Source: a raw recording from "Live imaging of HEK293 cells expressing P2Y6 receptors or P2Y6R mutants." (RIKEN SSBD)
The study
The authors examine redox-dependent internalization of P2Y6, a Gq-coupled receptor. This series films HEK293 cells expressing single cysteine-to-serine P2Y6 mutants, one field per mutant, each treated with UDP, apparently to test each mutant's signalling. No wild-type or empty-vector recording is available.

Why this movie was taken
It is the C148S recording. One fluorescence channel; the dye is inferred to be a cytosolic calcium indicator, brighter with more calcium (probably Fura-2 at 340 nm, not a ratio), not a receptor label. Which cells carry the receptor is unknown. Left: fluorescence in grey, fixed contrast, gamma 0.75. Right: same field as smoothed, background-subtracted dF/F against frames 8-17: dark grey no change, red +25%, orange +50%, yellow +75%, white +100% or more, blue -35%, light blue -70%; black is masked. 49 frames, 10 s apart (archive value), 0 to 8 min. UDP dose and time are unrecorded; addition at about 3 min (frames 18-19) is inferred. No bleaching or motion correction: dye fading reads blue, and movement makes paired red and blue edges. 8-bit export; scale unknown.

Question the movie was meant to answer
Does the fluorescence of cells expressing C148S P2Y6 change after UDP, and if so when, in which cells and for how long?

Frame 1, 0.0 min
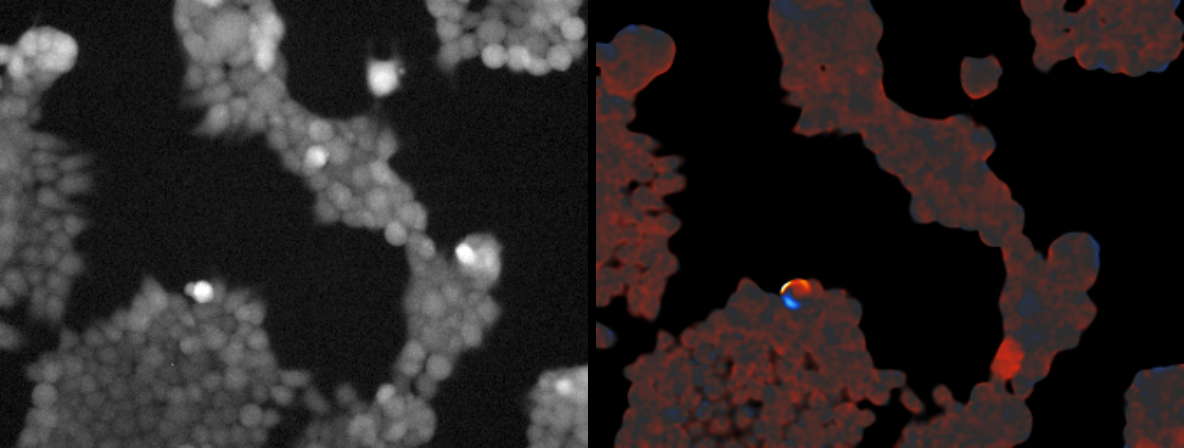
These HEK293 cells, growing as epithelial-like islands joined by a narrow strand, are the host for a mutant UDP receptor, P2Y6 C148S, in which one cysteine thiol is replaced by a serine hydroxyl. In P2Y6 signalling as known from other work, UDP activates Gq, phospholipase Cβ makes IP3, and IP3 receptors release calcium from the ER; SERCA and plasma-membrane pumps then clear it, while store-operated entry can prolong the rise. The experiment asks whether the mutant still drives that chain, with a presumed cytosolic calcium dye as readout. HEK293 cells natively express message for purinergic receptors such as P2Y1 [PMC3024950], so without a vector control endogenous nucleotide receptors could contribute.

For now the cells appear to be at rest. Nearly all sit about 2% above their later baseline, a weak, field-wide offset better explained by early dye fading than by shared signalling. Two touching cells low in the strand are almost 20% above their own baselines across their whole bodies while the other cells around them are not, so the pair is probably in a spontaneous calcium transient. A very bright rounded cell on the large island's margin shows paired gain and loss, meaning it shifts position. Such bright cells probably are thicker, dye-rich or unhealthy; brightness alone does not establish high calcium.

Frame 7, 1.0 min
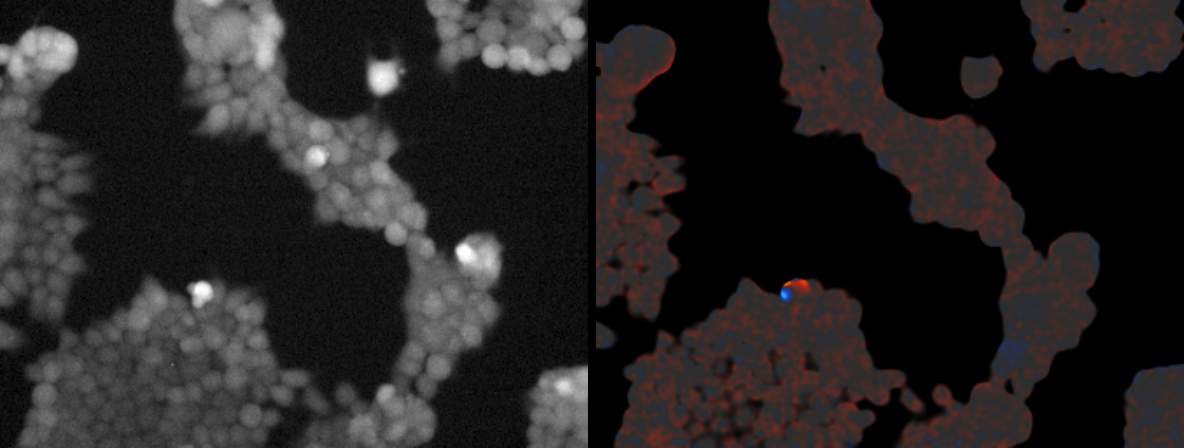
The pair of strand cells ends its spontaneous calcium transient quickly: both fall from almost 20% above their references to about 5-8% within 10 s and reach reference by about 0.3 min, then sit slightly below it, the upper cell still so at 1.0 min and the lower one nearly recovered. This fall fits closure of the calcium source while SERCA and plasma-membrane pumps clear the cytosol. The dip could be a true undershoot from vigorous pumping, but the references come from later frames and would be too high if the cells fire again then. The surrounding cells do not rise in turn, so no wave spreads from the pair.

The rest of the cells stay quiet. Their small shared excess shrinks gradually toward reference, supporting dye fading over signalling, though a slow settling of calcium is not excluded. The bright marginal cell keeps shifting and changes outline, with a small lobe appearing on its island-facing side, perhaps a bleb; its paired gain and loss therefore says little about calcium. All this precedes the inferred UDP addition, so C148S remains untested.

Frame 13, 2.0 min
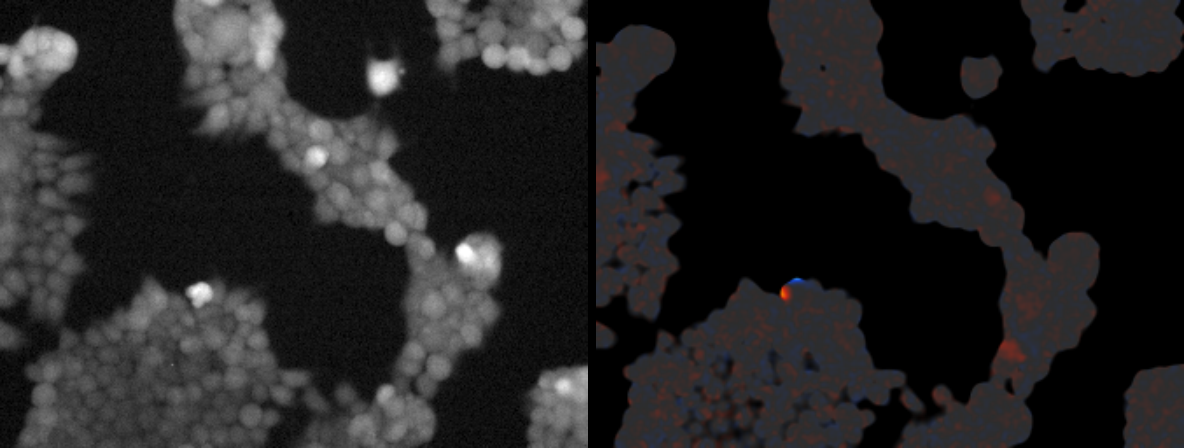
Several cells low in the strand now fire brief, mostly separate calcium transients before the inferred UDP addition. The lower cell of the original pair rises weakly, by 5-10%, from 1.2 min; a cell beside the pair reaches almost 20% at 1.5 min and is fading 10 s later; then the upper cell of the pair fires again to about 20% at 1.8 min together with one higher up, and both have largely fallen by 2.0 min. Such short pulses fit bursts of IP3-receptor release followed by rapid clearance. The refiring lies within the reference frames, so the pair's earlier dip was probably a raised reference rather than true undershoot.

The clustering hints at local coupling, perhaps leaked nucleotides or gap junctions, which HEK293 cells do form natively from Cx43 and Cx45 [PMC11346430], but no ordered front crosses the cells. Faint rises elsewhere are marginal. Most cells stay flat; the shared excess disappears as expected once these frames serve as the baseline. The bright marginal cell shifts again, reversing its gain and loss. This sporadic firing is the background any C148S response must exceed.

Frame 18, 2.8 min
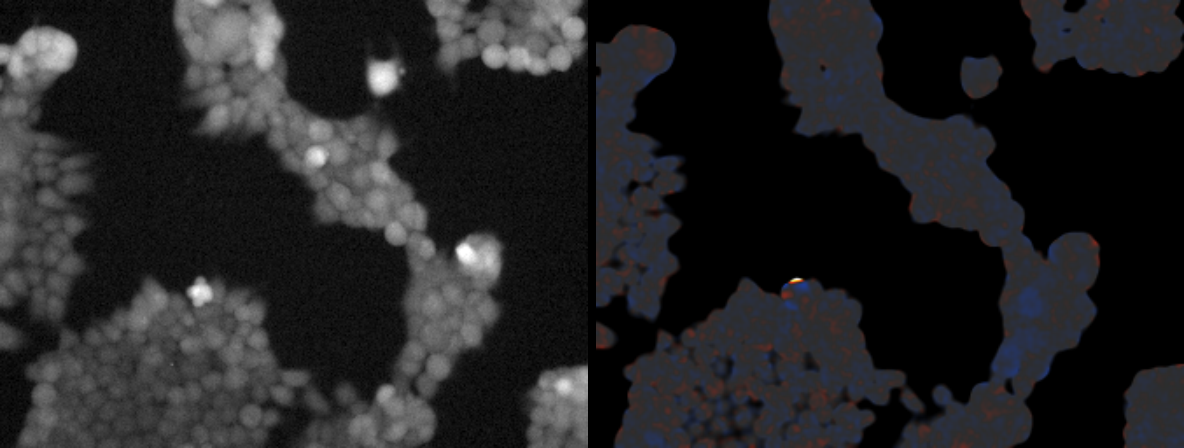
The strand cells finish clearing their spontaneous calcium pulses and fall quiet just before the inferred UDP addition. The upper cell of the lowest pair still sits about 10% above reference at 2.0 min, is near it at 2.2 min and below it from 2.3 min; the cells above it dip from about 2.2 min, so it probably cleared slightly later. These are the cells that fired during the reference frames, so their own pulses raised their baselines: the dip most likely marks a return to rest, not calcium pumped below resting level. Their later UDP responses will therefore be slightly underestimated.

No clear new transient follows; a faint rise at the upper end of the strand at about 2.2-2.5 min is marginal. Elsewhere cells stay flat, with a slight downward drift that fits dye fading. The bright marginal cell becomes more lobed and gains signal along its outer edge, suggesting blebbing or movement rather than calcium release. C148S is still untested, but the field now offers a quiet starting point.

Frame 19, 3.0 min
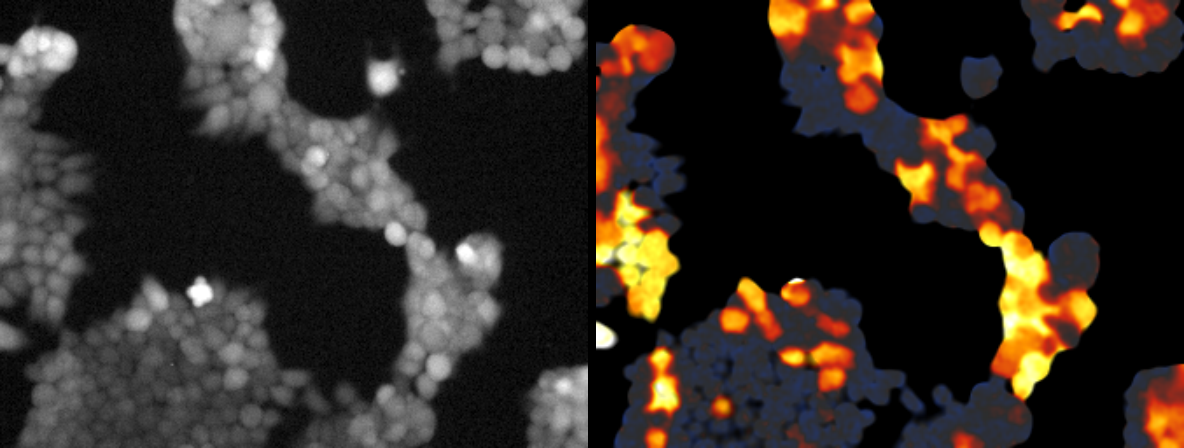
Cells in every island abruptly raise calcium within one 10 s interval, the first sign that the C148S field responds to the inferred UDP addition. Near-simultaneous onset across separate islands fits a bath-delivered agonist better than a wave passed between cells, and the cell-free medium dims in the same interval, as a solution change could make it. Sharp boundaries between active and silent neighbours argue against a focus or lamp change. The speed fits Gq, phospholipase Cβ and IP3 driving ER calcium release, though this recording cannot identify the source.

About 40% of cells respond. The lower strand does so most uniformly, many cells gaining 50 to nearly 100%, and the left island's lower tip gains 60-75%. In the large island scattered cells on the left flank, upper margin and interior rise by 30-90%, while most of it stays at baseline, as do the rounded cluster beside the strand and the isolated bright cell; these may carry little receptor or have a longer delay. The bright marginal cell brightens by about a third across its whole body without changing outline, so it probably responds too. C148S probably permits signalling, but without a vector control endogenous receptors or addition-triggered ATP release remain possible.

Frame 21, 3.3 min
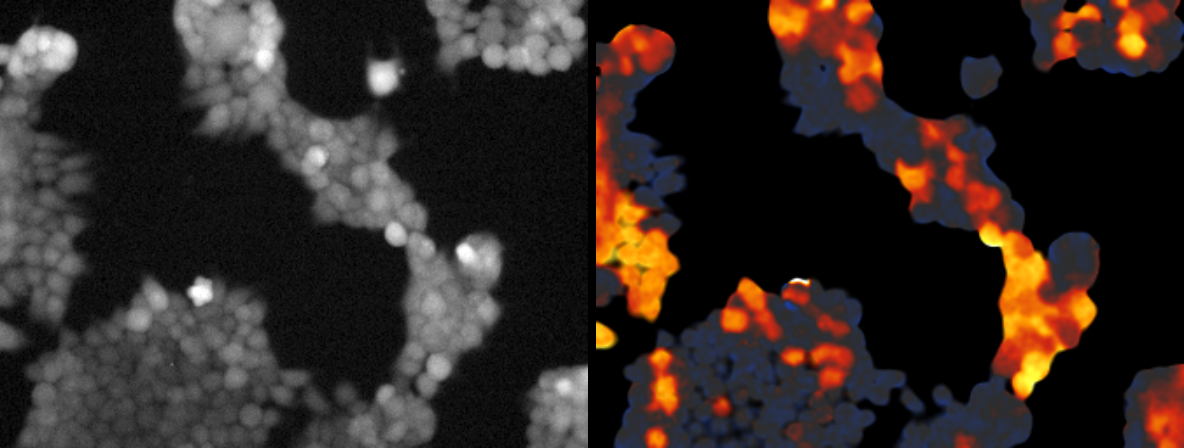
The responding cells have passed their peak and are now clearing calcium while most remain well above rest. Most of the lower strand falls to about 50-65% over 20 s, several mid-strand cells fall from 45-60% to about 10-35%, and the strongest cell at the field's edge drops from about 100% to near 60%. The lower strand's decline is slower than that of the spontaneous pulses, which largely cleared in 10-20 s. It fits continuing IP3-driven release or calcium entry partly offsetting SERCA and plasma-membrane pumps, though dye saturation or slow unbinding could also stretch it.

Decay is not synchronous: the strand's lowest cells and the round cell at its neck stay high, and in the upper-right island one cell dips and partly recovers.

A few quiet cells join late. In the upper-right island two cells bordering early responders jump at 3.2 min, one from near baseline to about 70%, and a patch at the left island's edge also rises late. A 10 s longer delay fits weaker local receptor drive or calcium and IP3 passed from the active neighbour. The rounded cluster and the other silent cells stay silent, which favours low receptor or poor coupling over late UDP arrival there.

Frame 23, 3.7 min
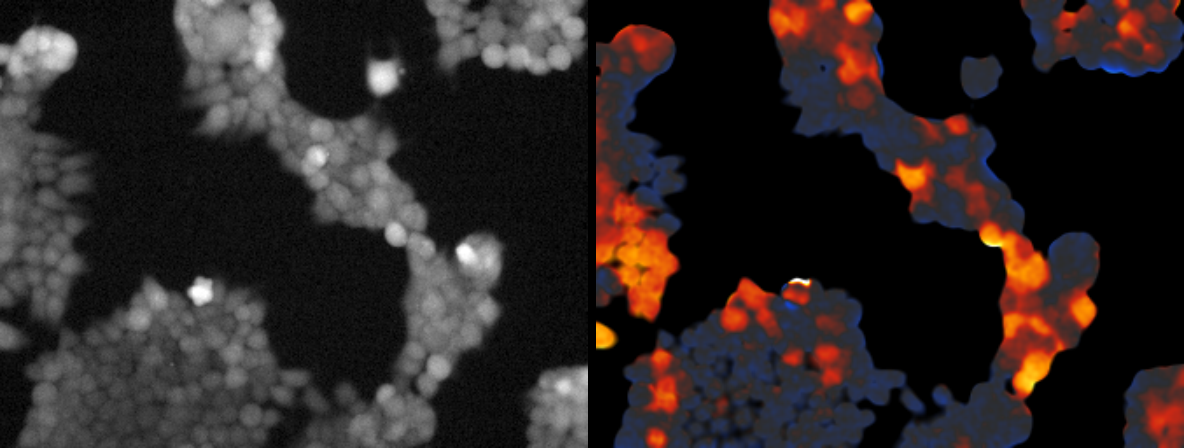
The responding cells keep clearing calcium, but out of step, and some fire again as they do so. In the mid-strand, a group near the outer edge rebounds from about 7-34% to 40-55% at 3.5 min, nearly its height at 3.0 min, then mostly drops to baseline within 10 s; one member falls only partway. The steady cell group on the opposite edge also rises, from about 47 to 57%, and falls little. Nearby cells decline at the same time, so dose or lamp changes are unlikely. A second pulse 30 s after the first suggests oscillation, probably IP3 receptors reopening while agonist persists, though one rebound does not establish a rhythm.

The lower strand turns patchy: inner cells that held near 55% at 3.5 min plunge to about 10-15% within 10 s, while cells near the neck and at the bottom stay near 40-50%. So steep a drop means pumps can clear these cells quickly once release stops; the plateau elsewhere could reflect receptor level, refilling or calcium entry. The neck cell's bright rim may partly be movement, as opposing edges darken. The silent cells remain silent, so the response is fading without further spread.

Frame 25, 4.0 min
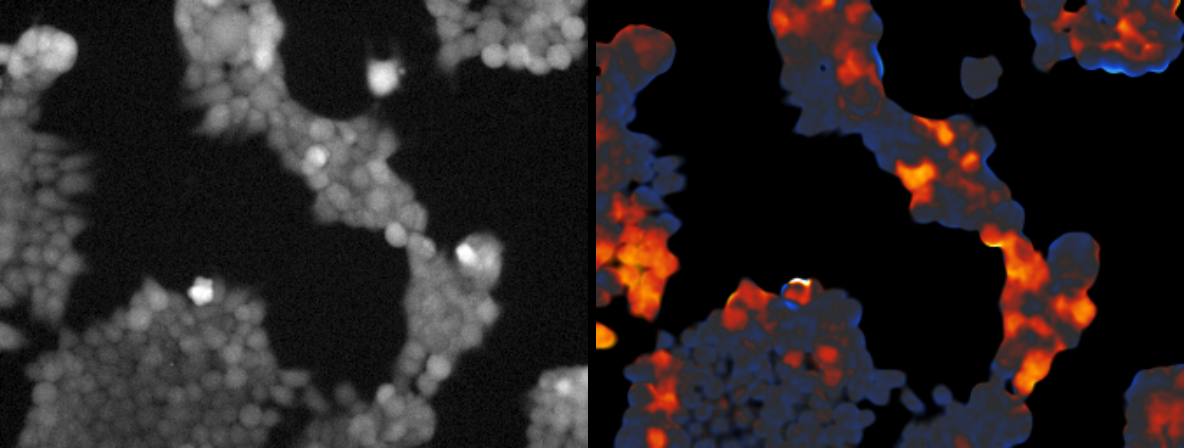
Single cells now fire brief calcium pulses while the wider response slowly fades, and the mid-strand pulses have become an oscillation. Two outer-edge mid-strand cells reach 40-50% at 4.0 min after lying at baseline, their third peak at 30 s spacing after 3.0 and 3.5 min. The cell lying between them fires 10 s earlier, reaching about 40% at 3.8 min and 12% by 4.0 min. Such pulses fit IP3 receptors opening, being inhibited by calcium and recovering while agonist persists. The 10 s lead could be a small local wave through gap junctions or released ATP, or merely a different phase.

Two lower-strand cells and one in the upper-right island also spike for a single frame at 3.8 min, the strand pair from 10-15% to 50-70% and back below 25%. The whole field shifts slightly in that frame, so bright margins there, and the isolated cell's edge gain, are probably movement, but pulses inside the islands are too large and too central for that.

A mid-strand cell on the opposite edge holds near 50%, and the left island's lower tip near 40%, suggesting sustained release or calcium entry, though dye saturation could contribute. One inner lower-strand cell reaches baseline. The silent cells remain unrecruited.

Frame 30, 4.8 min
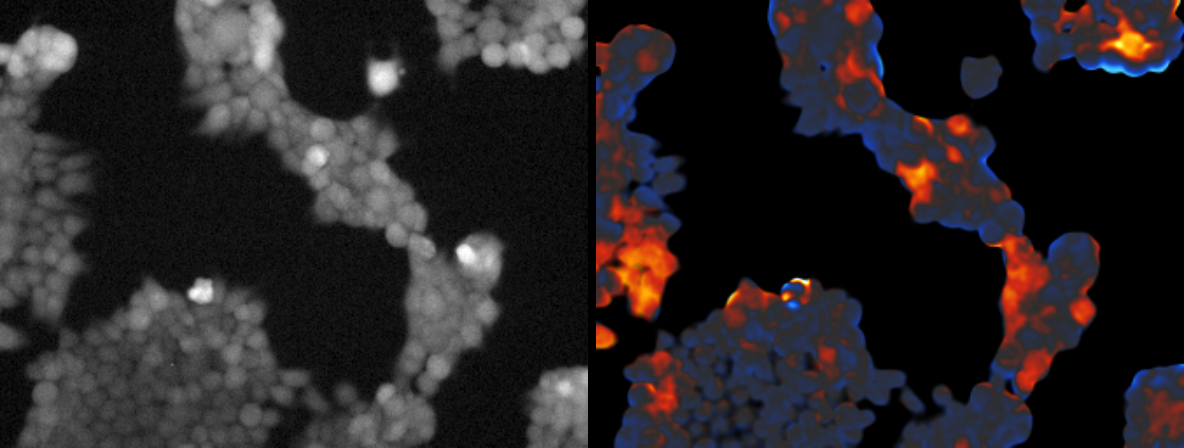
The mid-strand cells keep a clear calcium oscillation. The outer-edge pair fires together again at 4.5 min, its fourth peak in a row at 30 s spacing, and lies near baseline between. The cell between them fires at 4.3 and 4.8 min, and one at the strand's upper edge at 4.2 and 4.8 min; all are quiet at 4.7 min. Repeats this regular fit IP3 receptors opening, being inhibited by calcium and recovering while IP3 persists. The middle cell again precedes the pair by 10 s, which hints at local coupling but is only one sampling step.

Faster oscillation runs elsewhere: an inner lower-strand cell and one in the upper-right island peak at 4.2 and again at 4.5 min, continuing from their 3.8 min spikes. A 20 s period is the shortest this sampling can show, so the true rate may be higher.

Other cells sustain or lose their response. The steady mid-strand cell stays near 50% and the left island's lower tip near 40%, the neck cell reaches baseline by 4.5 min, and the lower strand mostly slips towards 20-40%. In the upper-right island the late-starting cell fires again, to about 55% at 4.8 min, some 100 s after its first peak, so strong release remains possible. Silent cells stay silent.

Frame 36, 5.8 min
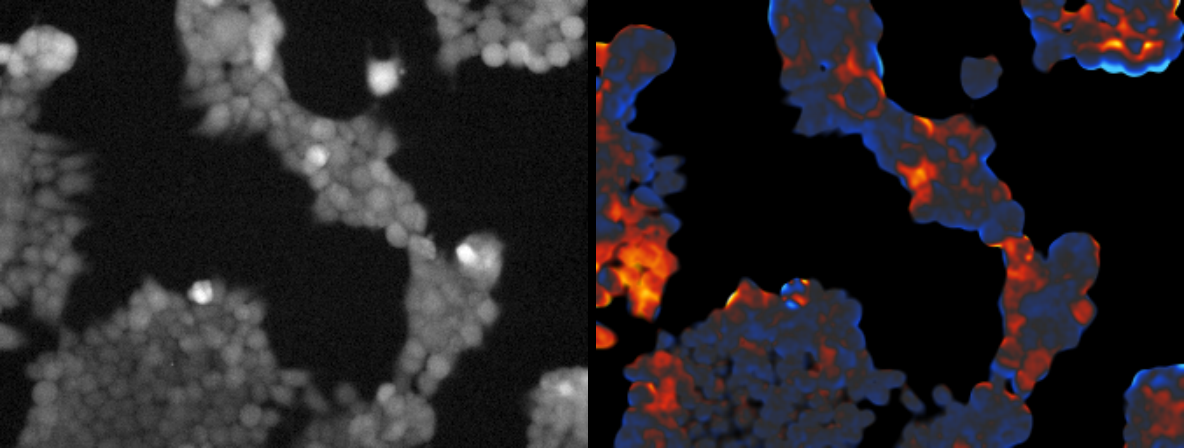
The mid-strand cells keep oscillating, but the oscillation is running down. The best-resolved cell peaks at 43% at 5.0 min, reaches baseline by 5.3 min and peaks again at 35% at 5.7 min before falling within 10 s. Its successive peaks since onset shrink steadily, from 60 through 55, 50, 48 and 43 to 35%, and the last interval stretches from 30 to 40 s. Shrinking, slowing pulses fit falling IP3 or partly emptied stores rather than a steady drive. A second outer-edge cell stays locked to it although the cell between them fires out of step, which does not fit simple synchrony through gap junctions; 10 s sampling could hide a lag.

The upper-right cell ends its late surge by 5.2 min; the thin bright outlines left there may be movement. The faster pulses in the lower strand fade out. Its inner margin slips from about 30% to nearer 15% and cells behind drift below reference, fitting clearance plus dye fading. The left island's lower tip stays near 35-40%, while the steady mid-strand cell declines slowly from about 45 to 37%, suggesting continued entry or release. Silent cells remain unrecruited.

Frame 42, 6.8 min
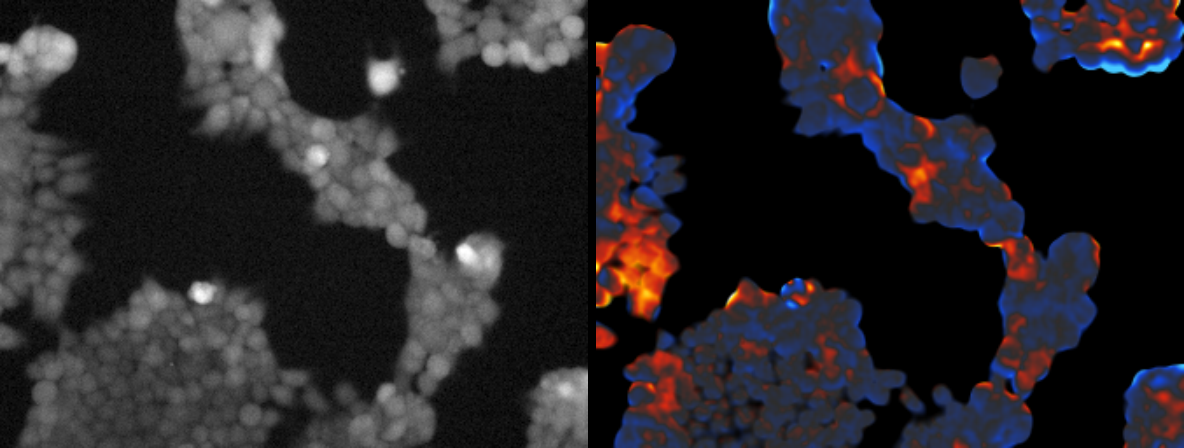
The mid-strand cells stop oscillating. The last pulse at their outer edge is back at baseline by 6.0 min, and none follows through 6.8 min, well past the 30-40 s repeat seen earlier. Because the pulses shrank and spaced out before they ended, IP3 has probably slid below what regenerative release needs, through receptor desensitization or internalization, UDP breakdown or Gq shut-off. Partly emptied ER stores could also silence the cells, and this dye cannot separate these causes.

The lower strand also finishes most of its slow clearance. Its inner margin is at or below reference by 6.2-6.3 min, and an outer-edge cell nears it, leaving patches just below the neck and farther down. Dye fading may exaggerate this return.

The left island's lower tip stays near 35%, almost 4 min after onset, so continued calcium entry remains possible there. The steady mid-strand cell slips from about 37 to 31% while its very bright neighbour barely moves; having jumped with the others at onset, it more likely holds a waning calcium plateau than a displaced neighbour's light. Silent cells remain unrecruited.

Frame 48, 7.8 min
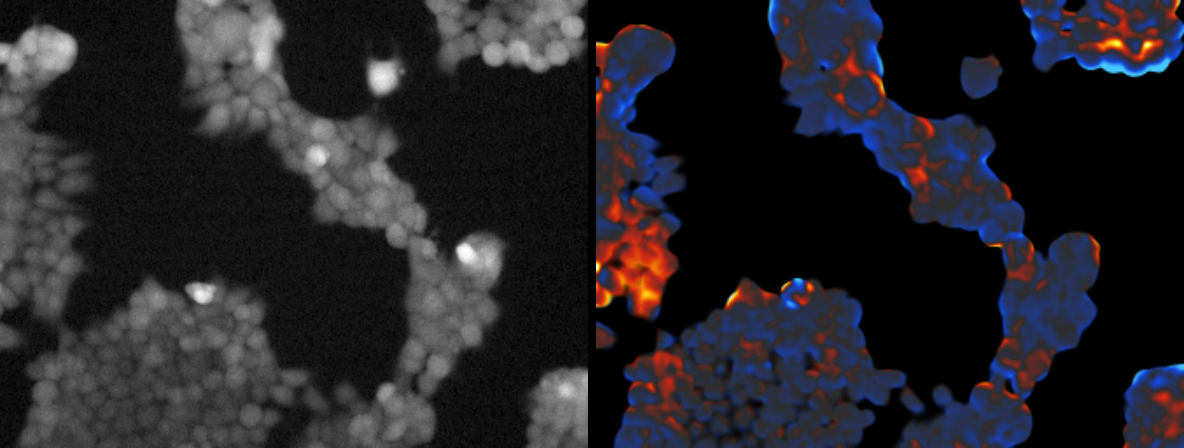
The C148S field settles towards rest, leaving only a slowly fading plateau. The left island's lower tip slips gradually, parts of it from about 37 to 27% and others staying near 35%, without pulses, yet remains raised almost 5 min after onset. This fits weak calcium entry or residual release being slowly overtaken by SERCA and plasma-membrane pumps, though dye fading must contribute and a small focus or position change could hold part of the gain.

The steady mid-strand cell drops faster, from about 30 to 15%, while its bright neighbour barely moves, so a calcium plateau is ending there. The neck's remaining signal weakens too. No oscillation resumes, so the mid-strand cells' quiet is more than a missed cycle.

A patch on the large island's left flank, which rose strongly at onset, fades from about 20% to 10-15%, the last of that island's response. The bright marginal cell flattens and changes outline again while its body stays at or below its resting brightness, indicating shape change rather than a new calcium response.

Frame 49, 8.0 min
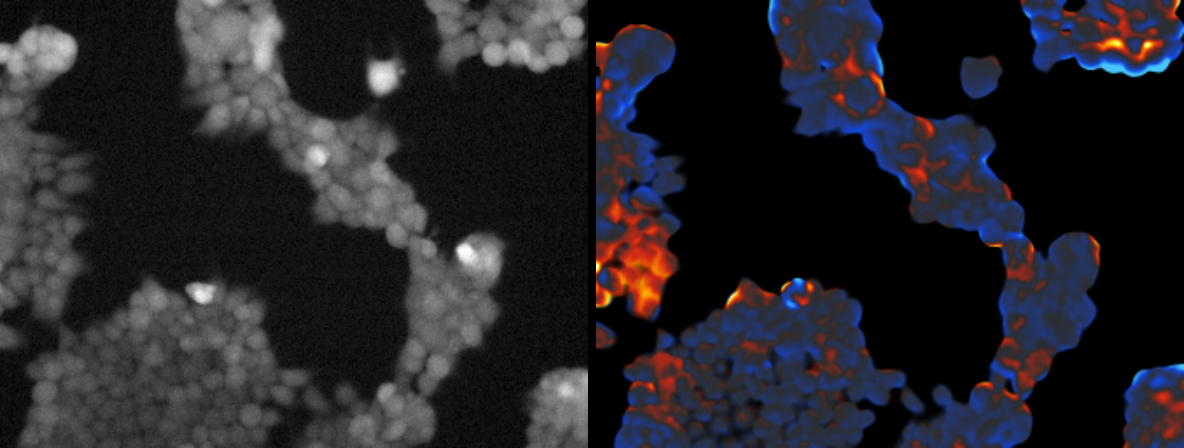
The C148S cells barely change in the last 10 s, so the field ends near rest with a few raised patches and no renewed oscillation. The left island's lower tip holds at about 25-35%, and the steady mid-strand cell stays near 15%, so neither clearly continues its decline. A faint, branching gain of about 20-25% in the mid-strand follows cell borders rather than filling a cell. With no later frame to confirm it, slight movement is likelier than a new pulse.

Over the whole movie, about 40% of cells respond within one 10 s interval at about 3.0 min, most strongly in the lower strand and the left island's lower tip. Most lose half their rise within about 40 s and clear over the next 1-3 min, some mid-strand cells pulse at 30-40 s intervals from onset until about 5.7 min with shrinking peaks, and the left tip remains raised for 5 min. C148S therefore probably still couples to calcium release, but without vector or wild-type recordings, endogenous receptors remain possible, and normal strength or redox-dependent internalization cannot be judged.

